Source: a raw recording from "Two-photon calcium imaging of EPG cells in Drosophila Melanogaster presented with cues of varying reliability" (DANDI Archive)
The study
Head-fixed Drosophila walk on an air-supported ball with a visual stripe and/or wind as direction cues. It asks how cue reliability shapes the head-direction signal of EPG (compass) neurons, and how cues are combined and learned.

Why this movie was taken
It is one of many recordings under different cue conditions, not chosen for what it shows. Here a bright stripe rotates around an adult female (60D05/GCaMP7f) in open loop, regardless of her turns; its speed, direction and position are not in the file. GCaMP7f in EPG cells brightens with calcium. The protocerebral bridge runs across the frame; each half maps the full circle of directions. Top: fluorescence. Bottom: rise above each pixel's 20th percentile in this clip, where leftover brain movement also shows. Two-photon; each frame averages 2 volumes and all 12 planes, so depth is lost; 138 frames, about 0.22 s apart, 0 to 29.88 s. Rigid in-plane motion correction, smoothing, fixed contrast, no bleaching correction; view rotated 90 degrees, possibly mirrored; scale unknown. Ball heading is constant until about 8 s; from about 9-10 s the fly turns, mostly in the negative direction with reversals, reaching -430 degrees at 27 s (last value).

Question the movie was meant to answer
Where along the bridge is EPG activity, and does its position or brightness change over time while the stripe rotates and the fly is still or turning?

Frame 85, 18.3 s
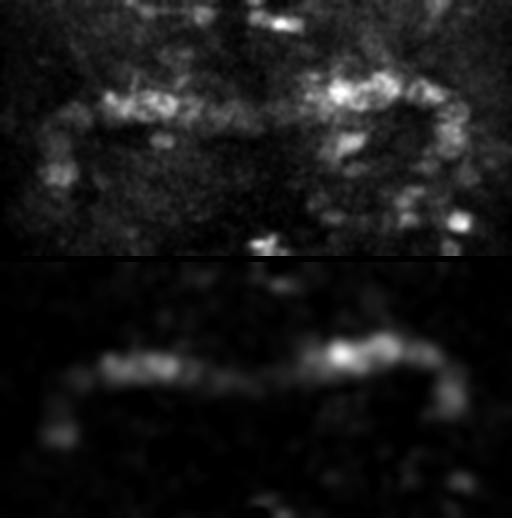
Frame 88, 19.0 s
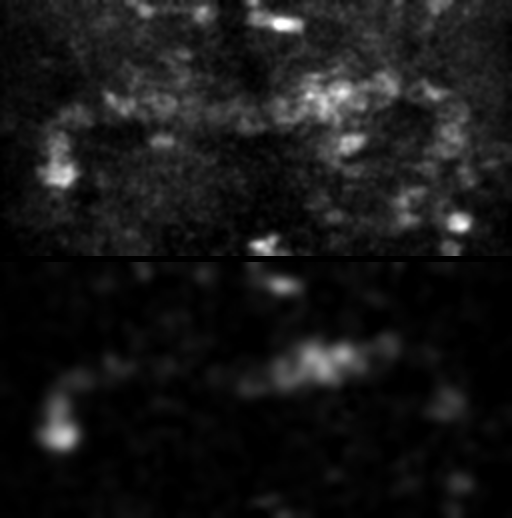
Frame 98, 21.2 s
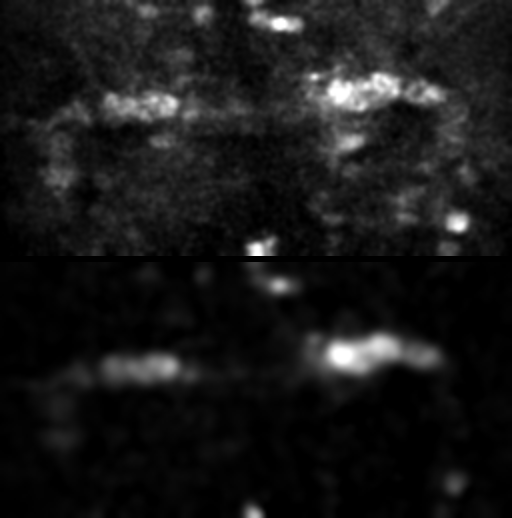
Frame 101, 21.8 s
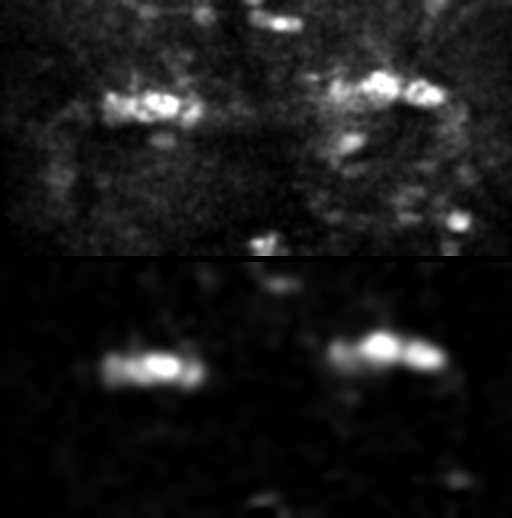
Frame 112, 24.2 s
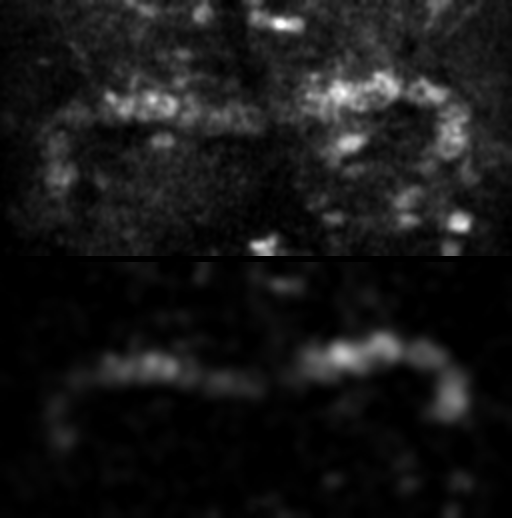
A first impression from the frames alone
The bump appears to split into two opposite-moving branches that meet on the far side of the ring. Seen in frames: at 18.3-18.8 and 24.2-24.6 s the main activity slides back toward the second half's midline. At the same time the second half's outermost tip and the first half's midline end stay lit or brighten while glomeruli just behind them fade, and the peaks are lower. The two ends become one heading again within about 0.7 s. Established knowledge: the ends of each half adjoin on the ring, and EPG networks normally keep a single bump. Inference: conflicting stripe and self-motion inputs may create transient bidirectional propagation followed by merging, a breach of the single-bump rule. Alternatives are simple loss of drive with broadening, or indicator decay on one flank plus a jump. Lower peaks with wider activity would fit shared inhibition normalising total output.

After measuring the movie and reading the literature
Fly compass signal may split during one switch
As a stripe circled one walking fly, its compass signal spread backward at all four of one kind of switch, and at one of them it seemed to sit on two sides at once for two frames before re-forming at a new place.

Simultaneous activity on both sides cannot be settled here: it needs full-rate imaging and the stripe position. After removing calcium decay, two separated humps in both bridge halves remain in only 1 of 4 switches.

EPG neurons hold the fly's sense of direction as one patch on a ring, shown once in each half of the bridge. In this fly the patch cycles every 5.75 s, about 63 degrees per second, close to a listed stripe speed of 60. It dwells in two broad positions and switches between them. One kind of switch, near 12, 18, 24 and 29.7 s, is the reported event.

The firm part is the backward spread. In 4 of 4 switches, glomeruli behind the patch light up again while its centre is still active. Decay cannot make a signal rise.

The forward part is weaker. In raw signal the second half's tip and the first half's midline end outlast their neighbours at 18 and 24 s, giving two humps with a dark old centre; at 12 s they only decay, and at 29.7 s the clip ends. After deconvolution the 24 s event holds for two frames, in both halves and at three decay constants; the 18 s event fails in the second half.

Could averaging make it? Each frame averages two volumes and all 12 planes, so an old and a new patch can share a frame. Single patches that sweep or simply jump never gave both signs (0 of 486 for each type), but one that slides backward and then jumps did (28 of 1728; 126 of 1728 in a grid centred on the best cases). None of these matched the 24 s event after deconvolution (0 of 1728, largest 0.18 against 0.23), a small margin. Mean projection and light scatter could also inflate the faint midline sectors.

So the best account is a backward slide followed by a cross-fade. A true split rests on one event in one fly. Two fronts meeting are not shown: filling runs backward in the second half and has no consistent order in the first. Constant total activity is not supported: raw and normalised sums both fall.

The cause is untested. Turning reverses near the three complete switches, but the backward spread begins before the one-second heading samples reverse.

It does not clearly repeat in 0 of 5 other movies; a clean-signal fly shows none, and the index fires in noisy movies.

The nearest paper opened is the source, which fits one bump per time point and drops poor fits from group analyses. I found no mention of a split but could not see Extended Data Fig. 7. Key fly papers would not open. I rate it a modest case of a known kind.

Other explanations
(1) True two-front split, both sides active at once and merging: about 20%; rests on one event (24 s) that survives deconvolution in both halves; no consistent forward filling order through E to S1. (2) Pure backward sweep with no jump: fits 12 s and perhaps 29.7 s, but gives no raw two humps (0 of 486), so fails at 18 and 24 s; about 10% as a full account. (3) Forward motion or plain jump plus indicator decay: 0 of 486 joint hits each; about 3%. Plain jumps alone reach two humps (11 of 486) or rebound (11 of 486), never both. (4) Uniform broadening or loss of drive: S6-8 fall below both flanks at 18 and 24 s, so not uniform; summed activity does fall, so lower drive may contribute; about 5%. (5) Constant total through shared inhibition: not supported, raw and normalised sums fall. (6) Movement, focus or midline scatter: unlikely for S4; E and S9 are faint and could be inflated.

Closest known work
PMC12321575 (opened) is nearest: same data set, EPG cells in the bridge, open-loop stripe, bump width and cue shifts by one-bump fits; no split found. What remains as new is only the shape of a switch, in one fly. PMC5440168 (opened, passages): two bumps in the bridge are one per half, the normal state; states that cue jumps reset the bump; not two humps within a half. PMC5955911 (opened, passages): attractor theory with a combined two-bump state under conflicting input; not fly data. PMC11365315 (opened, passages): ring-attractor model going from averaging to winner-take-all; cites fly compass cells following one of two stripes. PMC9584540 (abstract only): multi-bump ring models. Fly work on bump flow versus jump (Kim 2017) and stripe experiments (Seelig and Jayaraman 2015; Kim 2019) was not read; PMC4704792 and PMC8115876, tried as likely ids, would not open, so a direct precedent may exist.

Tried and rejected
My earlier statement that no single-bump simulation reproduces the pattern was wrong: it used one slide-then-jump timing (0 of 432); wider timing gives 28 and 126 of 1728. A simpler two-flank index was rejected because single-bump simulations reach 0.16-0.28, as high as the data at 0.20. The von Mises R2 comparison was demoted. The first wider simulation grid gave raw two-hump indices up to 0.21 for plain jumps. Fourier phase served only to check sector order. The still period (0-8 s) was too dim at its switches to serve as a control (mean rise about 4 units at 7.6 s). The equal-arc index used for other movies is rough and noisy movies pass it often.

